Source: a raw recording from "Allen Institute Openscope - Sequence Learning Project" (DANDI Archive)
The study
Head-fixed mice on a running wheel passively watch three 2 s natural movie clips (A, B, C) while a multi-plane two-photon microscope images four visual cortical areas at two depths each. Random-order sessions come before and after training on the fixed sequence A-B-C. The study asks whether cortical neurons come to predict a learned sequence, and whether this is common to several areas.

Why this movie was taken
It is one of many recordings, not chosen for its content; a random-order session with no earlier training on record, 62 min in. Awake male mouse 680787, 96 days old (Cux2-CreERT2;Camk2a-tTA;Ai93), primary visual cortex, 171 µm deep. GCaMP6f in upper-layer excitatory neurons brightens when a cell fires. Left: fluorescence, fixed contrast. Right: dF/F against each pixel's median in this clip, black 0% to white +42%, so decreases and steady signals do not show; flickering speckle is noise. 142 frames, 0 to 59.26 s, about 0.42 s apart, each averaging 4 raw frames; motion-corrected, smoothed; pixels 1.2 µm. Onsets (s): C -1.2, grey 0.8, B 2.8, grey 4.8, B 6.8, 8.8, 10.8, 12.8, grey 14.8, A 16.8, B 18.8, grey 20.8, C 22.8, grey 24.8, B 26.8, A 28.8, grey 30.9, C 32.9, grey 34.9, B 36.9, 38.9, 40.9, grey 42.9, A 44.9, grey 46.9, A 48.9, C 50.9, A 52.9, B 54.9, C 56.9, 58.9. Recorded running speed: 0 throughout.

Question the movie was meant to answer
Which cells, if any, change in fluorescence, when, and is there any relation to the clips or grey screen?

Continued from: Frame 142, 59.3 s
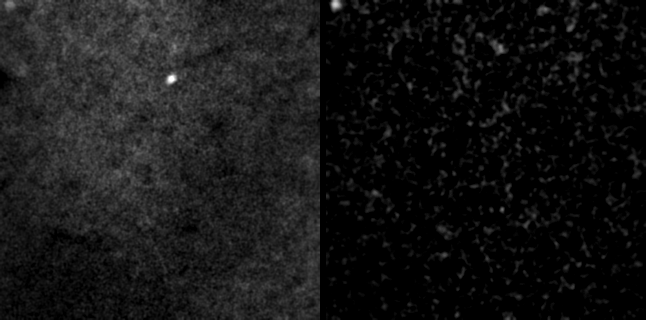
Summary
Upper-layer pyramidal neurons in V1 combine thalamic input relayed through layer 4 with recurrent and feedback input. Spikes admit calcium, which GCaMP6f reports. Firing was sparse, usually a few somata at a time, with near silence in much of the grey (for example 15.5-16.8 s and 43.3-44.6 s). Clip B recruited the most cells: about 2.5 active spots per frame, against 1.3 in A, 0.8 in C and 0.7 in grey. Lower-right, bottom-edge and lower left-of-centre neurons tended to fire 0.6-1.5 s into B (7.6, 12.2, 14.3, 20.2 and 38.2 s), then top-edge and upper-left neurons at 1.4-1.9 s (8.4, 12.6, 14.7 and 38.7 s). A soma below centre fired at the end of three of five A clips (18.9, 30.7, 46.7 s). Most signals faded within about a second, as expected when a brief burst ends and calcium is cleared. Participation varied: the top-edge cells missed the B clips starting at 18.8, 26.8 and 40.9 s and gave no late response at 38.9 s. In other mice, V1 neurons also answer natural movies sparsely, with well-timed but stochastic episodes (PMC8397750). One strongly labelled neuron burst at 22.7, 26.9, 48.8 and 53.0 s, each time with some dendritic signal. A diffuse signal rose and fell with clip phase.

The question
The movie answers this partly. Individual neurons clearly change fluorescence, and several keep to one clip and phase. For B: a top-edge soma late in six of eleven clips, once only weakly; the lower left-of-centre cell mid-clip in seven; and the bottom-edge cell in six; none was clearly active away from B apart from decaying signal. For A: the soma below centre at the clip's end (three of five) and one just above the strongly labelled neuron 0.9-1.3 s in (three of five, two of them modest). Shuffling clip labels between presentations rarely matched these (p below 0.01 for each cell), but the cells were chosen after seeing them respond, so this is support, not proof. Two somata lit together at the end of two C clips. A left-edge soma fired late in all three clips. No cell was reliably tied to grey; the strongly labelled neuron's bursts began in late grey three times and late in C once, and look spontaneous. Sequence learning cannot be assessed.

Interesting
1. The strongly labelled neuron fired four bursts with dendritic calcium, strongest at 26.9 s, and its soma stayed raised for several seconds afterwards. All four peaked close to a stimulus change, three at the end of grey, yet most changes had none. It could be intrinsically burst-prone, or altered by heavy indicator expression; abnormal population events were reported in one of seven mice of this genotype (PMC5604087), but this burst is confined to one cell. The bursts are certain, the cause is not. Patch recording from such cells and from dim neighbours, over many transitions, would test this.

2. The cells answering B changed over the minute. The lower-right cell fired in each of the first six B clips, once weakly, and not clearly in the last five; a central cell fired only in the fifth and sixth. The late-B cells fired through four consecutive B clips (6.8-14.8 s) but gave no late response in the second and third of three (38.9-42.9 s). Drifting excitability explains this better than adaptation alone. Confidence is low to moderate. Many repeats with pupil tracking, and repeat number varied independently of arousal, would separate them.

3. The diffuse signal was often high about 0.6 and 1.4 s into B and low late. Its larger rises, 5-9%, mostly scale with resting brightness, and its size at a given phase differs between repeats. Both favour neuropil activity over fixed screen light, though small focus changes are not excluded. Comparing it with clip luminance, and recording with the excitation laser blocked, would distinguish these.

